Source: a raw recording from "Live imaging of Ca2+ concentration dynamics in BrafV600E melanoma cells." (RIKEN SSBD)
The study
The authors ask what triggers Ca2+ transients in mouse tumour cells, used as a proxy for prostaglandin E2 secretion. The archive also holds intravital and whole-mouse movies.

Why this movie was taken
It is one of a set of 3-minute recordings of parental or Tbxa2r-knockout cells in six dishes, as medium and then thromboxane receptor agonists were added. Here, serum-starved cultured BrafV600E melanoma cells lacking the thromboxane A2 receptor receive 100 nM I-BOP, an agonist of that receptor. The time of addition is not recorded (inferred: around the start). Three medium-only steps came about 13, 9 and 4 min earlier (inferred); no washout is recorded. Wide-field, 40x, 19 frames about 10 s apart (4 s exposure), 0 to 180 s; 0.568 µm per pixel. Left: GCaMP6s in grey, brighter when cytosolic Ca2+ rises. Right: dF/F, black (0) through red and yellow to white (1 or more), relative to each pixel's 20th percentile, background included. Field-wide changes were subtracted; movement and focus shifts also appear, and a rise lasting the whole movie does not. Images are binned and lightly smoothed.

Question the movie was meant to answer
Does Ca2+ change in receptor-knockout cells given this agonist, and if so when and in which cells?

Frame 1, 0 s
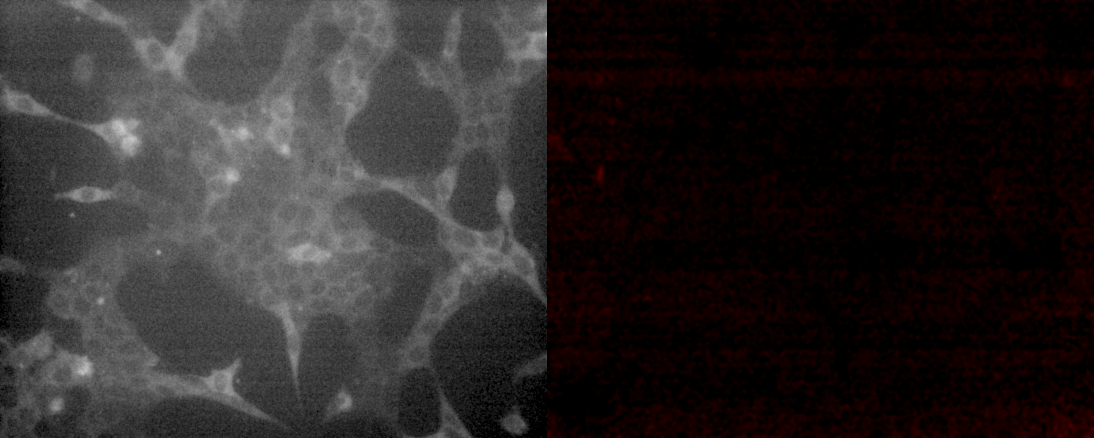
These BrafV600E melanoma cells grow as flat, tightly packed islands joined by spindle-shaped cells that stretch long processes across bare substrate. GCaMP6s fills their cytosol and is largely kept out of the nucleus, so many cells appear as rings around a dim centre. In cells that carry it, the thromboxane receptor typically couples through Gq to phospholipase C; the IP3 produced opens Ca2+ channels in the endoplasmic reticulum, and pumps then clear the Ca2+ over seconds to minutes. Raised Ca2+ can activate cytosolic phospholipase A2, which frees arachidonic acid for prostaglandin E2 synthesis, hence its use as a proxy for secretion. These cells lack the receptor, so I-BOP should find no target: a response would point to another receptor, mechanical disturbance from the addition, or spontaneous activity.

For now the population looks quiet, with dF/F near zero across islands and bridging cells alike, including the region enlarged. The faint speck near the tip of a spindle cell at the left edge is too small and isolated to call a transient. A few rounded or compact cells are bright without a dF/F signal; they may be thicker, express more sensor or hold steadily high Ca2+, which this measure would hide.

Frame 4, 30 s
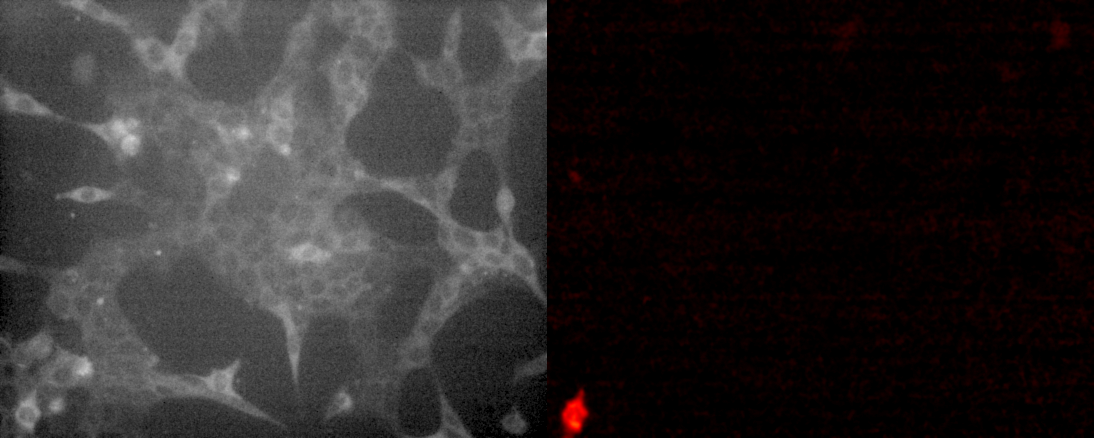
One cell in the lower-left cluster starts a Ca2+ transient while the rest of the population stays near baseline. Its dF/F is faintly raised at 20 s and climbs steeply by 30 s across the cell body and a short extension, and GCaMP6s now outlines it as a bright ring around a dimmer nucleus. A rise over 10 to 20 s fits Ca2+ release from the endoplasmic reticulum, perhaps with entry through the plasma membrane, but the movie cannot separate these sources.

Adjacent cells do not follow, so there is no visible spread through gap junctions or released ATP. Because these cells lack the thromboxane receptor, and an agonist bathing the dish would be expected to recruit many cells, this is probably spontaneous activity, though an off-target or mechanical trigger remains possible. Weak patches elsewhere do not exceed flicker.

The speck noted earlier drifts over bare substrate, so it is probably a loose particle rather than part of a spindle cell.

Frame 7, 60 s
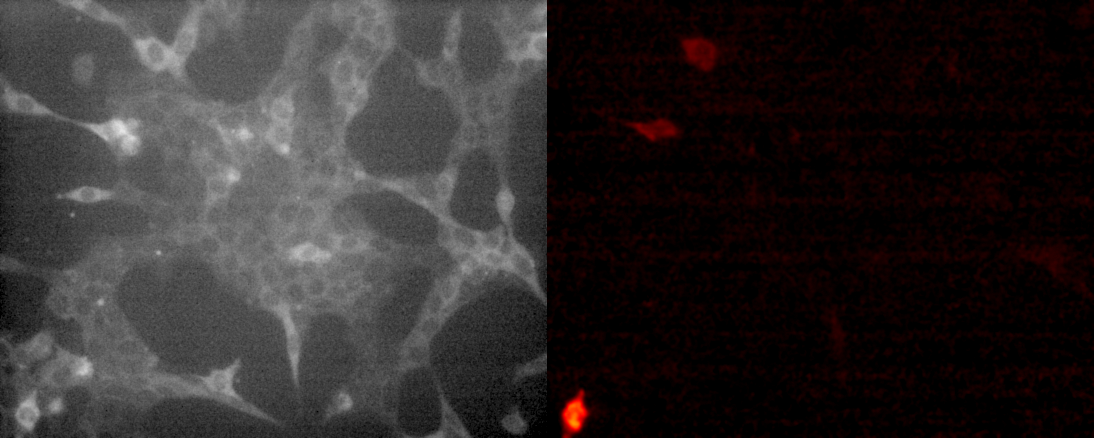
Ca2+ activity now appears in a few more cells, but most of the population stays silent. The lower-left cell holds its Ca2+ high from 30 to 60 s and its dF/F even edges upward, so release or entry is keeping pace with the pumps; store-operated entry could sustain this, though the movie cannot show it.

Two cells at the upper left, one at a branch point and a tapered one beside the bright rounded cluster, show weak signals at 50 s that strengthen by 60 s. The tapered cell's signal appears first as a streak along its process side, just visible at 40 s, and then fills the body, suggesting inward spread, although slight movement could contribute. A cell in the central island rises only at 50 s and is back near baseline by 60 s, probably a brief transient.

These starts are scattered, and no wave links them. Such sparse, uneven timing still fits spontaneous activity better than a shared I-BOP response, but a weak off-target effect in a few cells remains possible.

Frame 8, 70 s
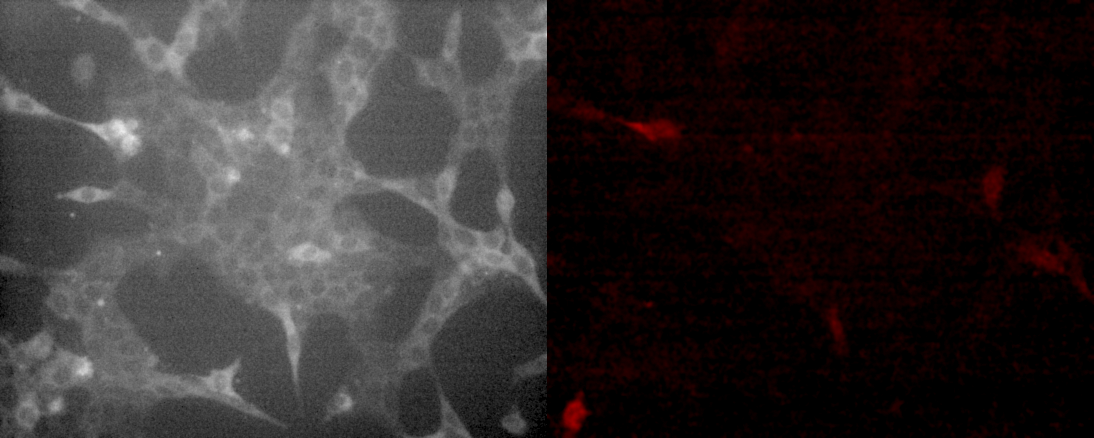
The first transients are ending as weaker ones appear elsewhere, so Ca2+ activity moves among a few cells without recruiting the population. In the lower-left cell, dF/F falls sharply after at least 30 s at a high level but stays above baseline: Ca2+ removal by pumps now outpaces release and entry. The branch-point cell is almost back to baseline, so its transient was much shorter.

The tapered cell stays raised, now most strongly where its process meets the body, and a weaker signal reaches along the process toward the spindle cell at the left edge. This could be Ca2+ spreading outward or a coupled neighbour joining in, but a small shift of a thin process would look similar, so the earlier suggestion of inward spread is less secure.

Faint rises also strengthen in the spindle cell below the central island and in bridging cells at the right. Most island cells remain silent, which still argues against a shared I-BOP response.

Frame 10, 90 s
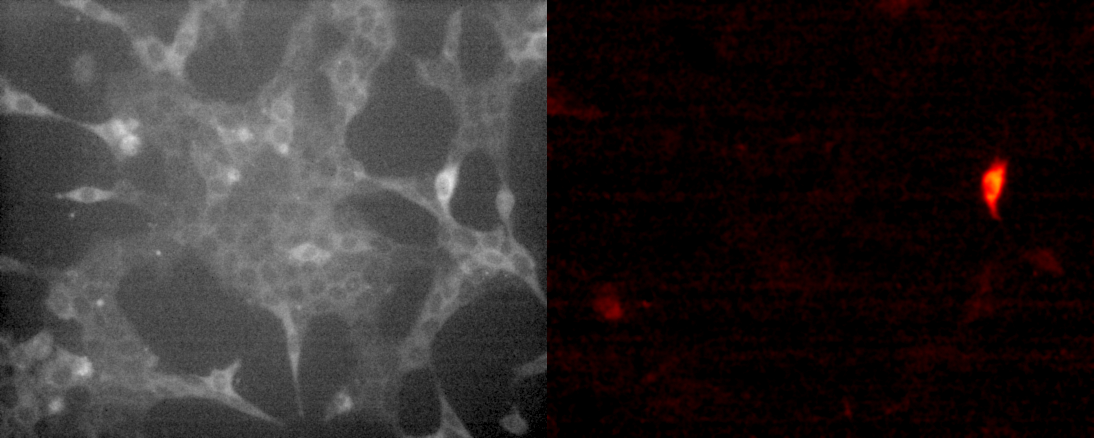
One bridging cell at the right now fires a strong Ca2+ transient, about as large as the lower-left cell's. Its dF/F is weak at 70 s, modestly higher at 80 s, then jumps by 90 s throughout the body and into its lower process. A slow foot before a steep upstroke would fit regenerative release, in which Ca2+ further opens IP3 receptors already primed by IP3, though Ca2+ entry could contribute.

A nearby cell at the junction of the strands peaks at 80 s and is fading by 90 s. Both were already raised at 70 s, so the strong upstroke did not trigger its neighbour; a shared local signal remains possible.

Earlier responders recover: the lower-left cell is at baseline by 80 s and the tapered cell nearly so by 90 s. The spindle cell at the left edge stays weakly raised from 70 to 90 s, brightest at the base of its process at 80 s and in its body at 90 s, favouring a separate or coupled response over mere process movement. A left-island cell begins a weak rise at 80 s that is stronger at 90 s. Activity remains sparse and staggered, still probably spontaneous.

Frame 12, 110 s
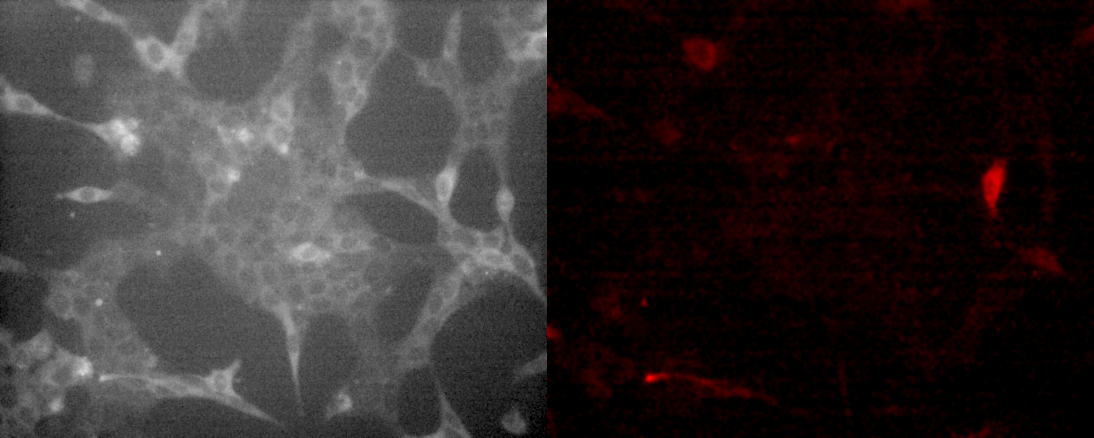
The bridging cell's strong Ca2+ transient is now ending while new rises begin far from it, so activity keeps shifting between isolated cells. The bridging cell holds its peak through 100 s, then drops to a clearly lower but still raised level by 110 s, so pumps now outpace release and entry. Its neighbour at the strand junction keeps a weak signal instead of finishing its recovery, and the left-island cell fades only gradually, still weakly raised at 110 s.

The cell at the upper-left branch point rises from 100 s and by 110 s forms a ring around its nucleus. It lies where the earlier responder did, so its two peaks are about 50 s apart, which suggests repetitive firing.

A long, thin process at the lower left brightens at its tip and in a patch farther along at 100 s, then along most of its length. The process brightens in place without shifting sideways, so this is probably Ca2+ rising and perhaps spreading within it, though slight local refocusing could look alike. Most cells stay silent, still without a shared I-BOP response.

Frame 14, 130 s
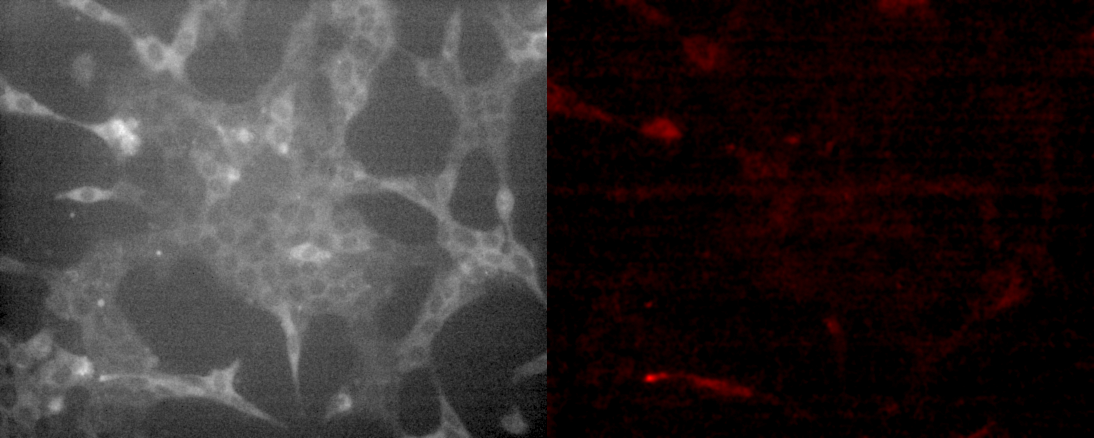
Strong Ca2+ activity ends on the right, leaving only weak, scattered signals. The bridging cell falls from a clear signal at 110 s to a faint one in its body and lower process at 120 s, and is almost at baseline by 130 s. Removal by pumps and exchangers therefore clears most of its Ca2+ within about 20 to 30 s of the peak. Its junction neighbour also fades, while cells in the strand below rise faintly.

At the upper left, the branch-point cell recovers only partly. A compact cell at the edge of the bright rounded cluster strengthens steadily; if this is the tapered cell, it is firing again about 60 s after its first transient, though the signal now lies a few micrometres nearer the cluster and a close neighbour could be responsible. The left-edge spindle cell is also weakly raised, so local coupling is possible.

The lower-left process stays raised without shifting sideways while the nearby angular cell body remains silent, suggesting a confined Ca2+ rise or, less likely, a lasting change in local focus. The faint band crossing cells and bare substrate is camera noise. There is still no population-wide response to I-BOP.

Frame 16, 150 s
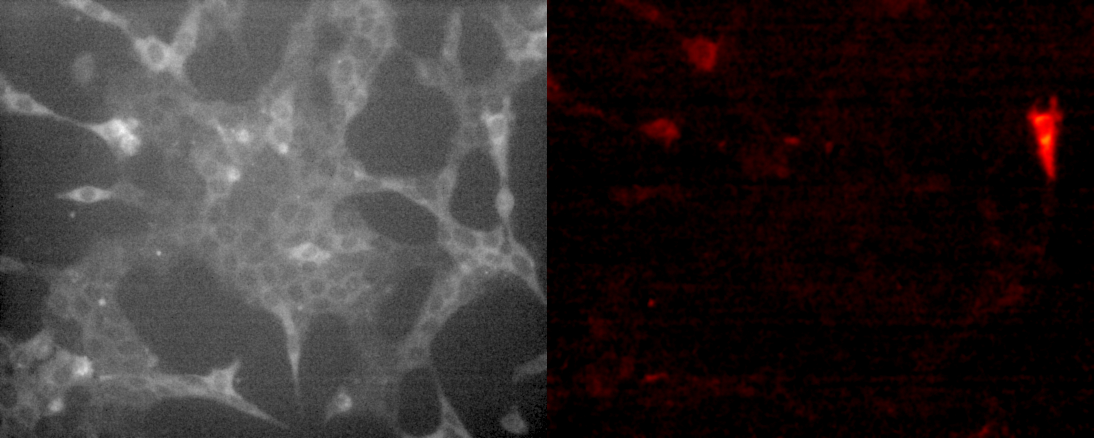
A wedge-shaped bridging cell on the right-hand strand now starts a strong Ca2+ transient. It is silent at 130 s, clearly raised across its body by 140 s and higher still by 150 s, when its short upper projections also stand out. No clear weak foot is visible at this sampling, so release, probably with some entry, outran removal within about 10 s. The signal fades where the cell narrows, and the rounded cell farther down the strand stays near baseline, so this rise does not visibly pass on.

At the upper left, the branch-point cell climbs again before fully recovering, suggesting repeated release. The compact cell beside the cluster holds its raised level through 150 s while the left-edge spindle cell declines, so the two do not follow one another closely. The lower-left process loses much of its signal, leaving a weak remnant brightest at its tip. That decline fits Ca2+ being removed from the process and argues against a lasting change in focus.

With one strong responder so late and most cells silent, activity still looks spontaneous rather than a shared I-BOP response.

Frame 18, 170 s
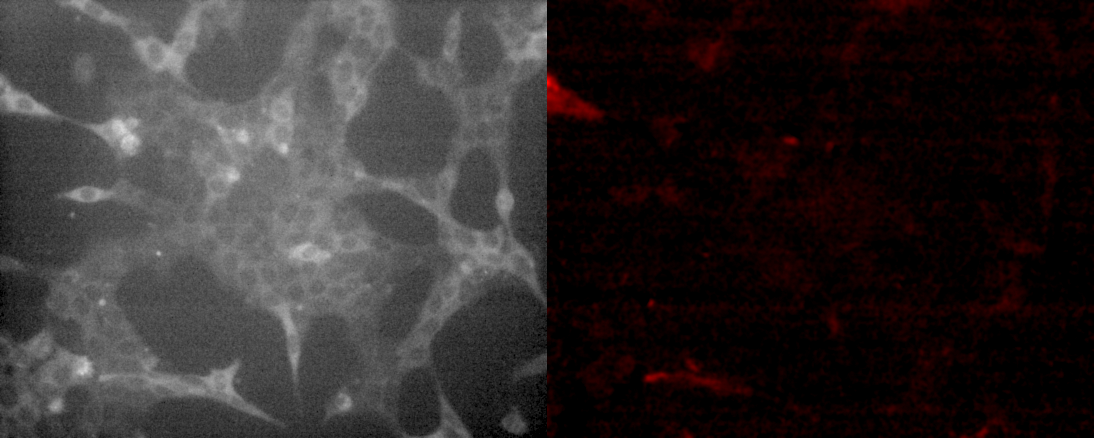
The wedge-shaped cell on the right ends its transient as the spindle cell at the left edge begins a strong one, so Ca2+ activity is still moving between distant cells. The wedge cell's body drops sharply by 160 s and is almost at baseline by 170 s, a faster recovery than the earlier bridging cell's. At 160 s its upper projection is brighter than before and outshines the body, then fades. Ca2+ may have reached this thin process late, or entered there locally, but movement or a contacting neighbour could look alike.

The left-edge cell rises weakly at 160 s, then strongly across its body and tapering process by 170 s. After its weaker rises, this suggests repeated firing. The compact cell at the far end of that process fades meanwhile, so coupling is possible but unproven.

The branch-point cell also declines. The lower-left process brightens again in the same place without its angular cell body, which favours confined Ca2+ release over sideways movement; local refocusing is not excluded. Most cells stay silent, without a shared I-BOP response.

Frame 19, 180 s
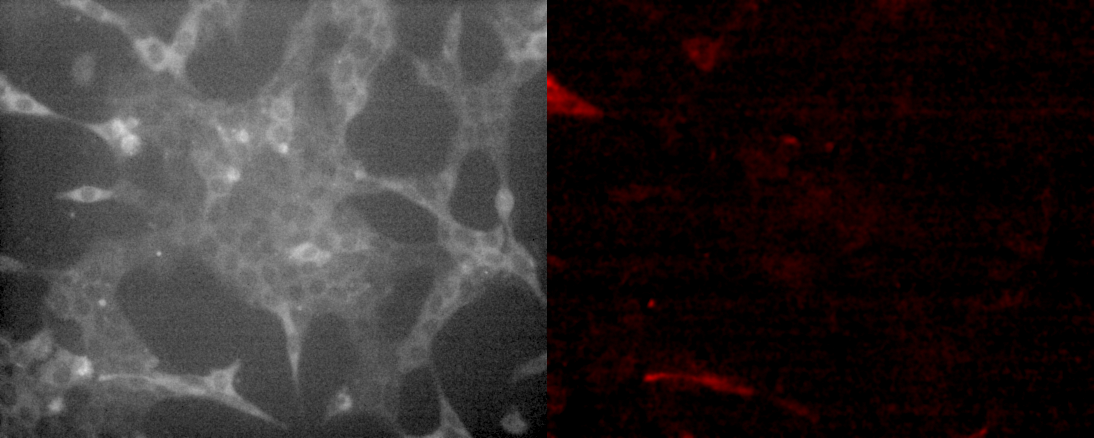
The left-edge spindle cell keeps its Ca2+ high as the movie ends, so release or entry still balances removal, and its recovery is not recorded. The branch-point cell rises weakly again around its nucleus, adding to its repeated activity.

In the lower-left process, dF/F strengthens into an almost continuous band, and a fainter signal appears in the process on the far side of the angular cell body, which itself stays near baseline. Thin processes can build up Ca2+ quickly because they have much membrane for little volume. The band keeps its position and width, which favours a Ca2+ rise over sideways movement, but a signal that skips the body could also belong to another cell alongside or reflect local refocusing.

Across 3 minutes, receptor-knockout cells show only sparse, staggered transients, some repeated, with no shared onset or wave. This fits loss of the I-BOP target and probably spontaneous activity, though only the medium-only and parental recordings can test whether I-BOP changes its frequency. A uniform or sustained rise would be hidden here.

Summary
These BrafV600E melanoma cells form packed islands joined by spindle-shaped bridging cells, and GCaMP6s reports their cytosolic Ca2+. A cell's Ca2+ rises when release from the endoplasmic reticulum, entry, or both outpace removal; this movie cannot separate these sources. Without the thromboxane receptor, I-BOP should have no Gq-coupled target.

The population starts quiet. A lower-left cell fires by 30 s, stays high through 60 s and returns to baseline by 80 s. Branch-point and tapered cells at the upper left show weaker rises around 50 to 70 s. A bridging cell on the right rises steeply at 90 s and nears baseline by 130 s; a wedge-shaped cell above it fires from 140 to 160 s. A compact cell at or beside the tapered one is raised from about 120 to 160 s. The left-edge spindle cell is weakly raised from 70 s, fires strongly from 170 s and is still high at 180 s. The branch-point cell rises repeatedly, and a lower-left process brightens from 100 to 130 s and again by 180 s. Most cells never respond visibly.

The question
Ca2+ does change, but only in a few scattered cells at different times, with no shared onset or wave. The clearest responders are the lower-left cell (30 to 60 s), the right bridging cell (90 to 110 s), the wedge-shaped cell (140 to 150 s) and the left-edge cell (170 to 180 s). The quiet frame at 0 s and the mostly silent islands throughout argue against a population response.

The movie answers when and where clearly, but only partly whether I-BOP matters. Probably this is spontaneous activity: a parental dish of this series, filmed before any addition, also contains an isolated strong transient and several weaker rises. That shows I-BOP is not needed for such events, but different dishes, densities and focus prevent comparing rates. The addition time is unrecorded, a uniform or lasting rise would be hidden, and this movie itself has no medium-only or parental comparison.

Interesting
1. Strong transients occur mainly in spindle, bridging or edge cells, rarely inside islands. Stretched or sparsely contacted cells may be more excitable. In MDCK epithelium the trend is opposite, with Ca2+ transients more frequent at higher cell density (PMC10945702). Confidence is moderate to low: there are few events, and out-of-focus light in dense islands could mask rises. Test: confocal imaging with event rates per cell, scored by neighbour number and shape, across densities.

2. The branch-point cell rises near 60, 110 and 150 s, suggesting repetitive Ca2+ release, perhaps from IP3 receptor cycling. Confidence is moderate for repetition, low for mechanism or regular timing. Test: longer, faster recordings, with phospholipase C or IP3 receptor inhibitors, and in Ca2+-free medium.

3. The lower-left process brightens, partly fades and brightens again while the adjacent angular cell body stays near baseline. It may hold a confined Ca2+ domain, or belong to another cell lying alongside. It keeps its position and width as it brightens, which argues against sideways movement. Confidence is moderate that Ca2+ rises, low for its confinement to one cell's process, because local refocusing is not excluded. Test: co-express a Ca2+-insensitive fluorescent protein for ratio imaging, with a membrane label to trace ownership.

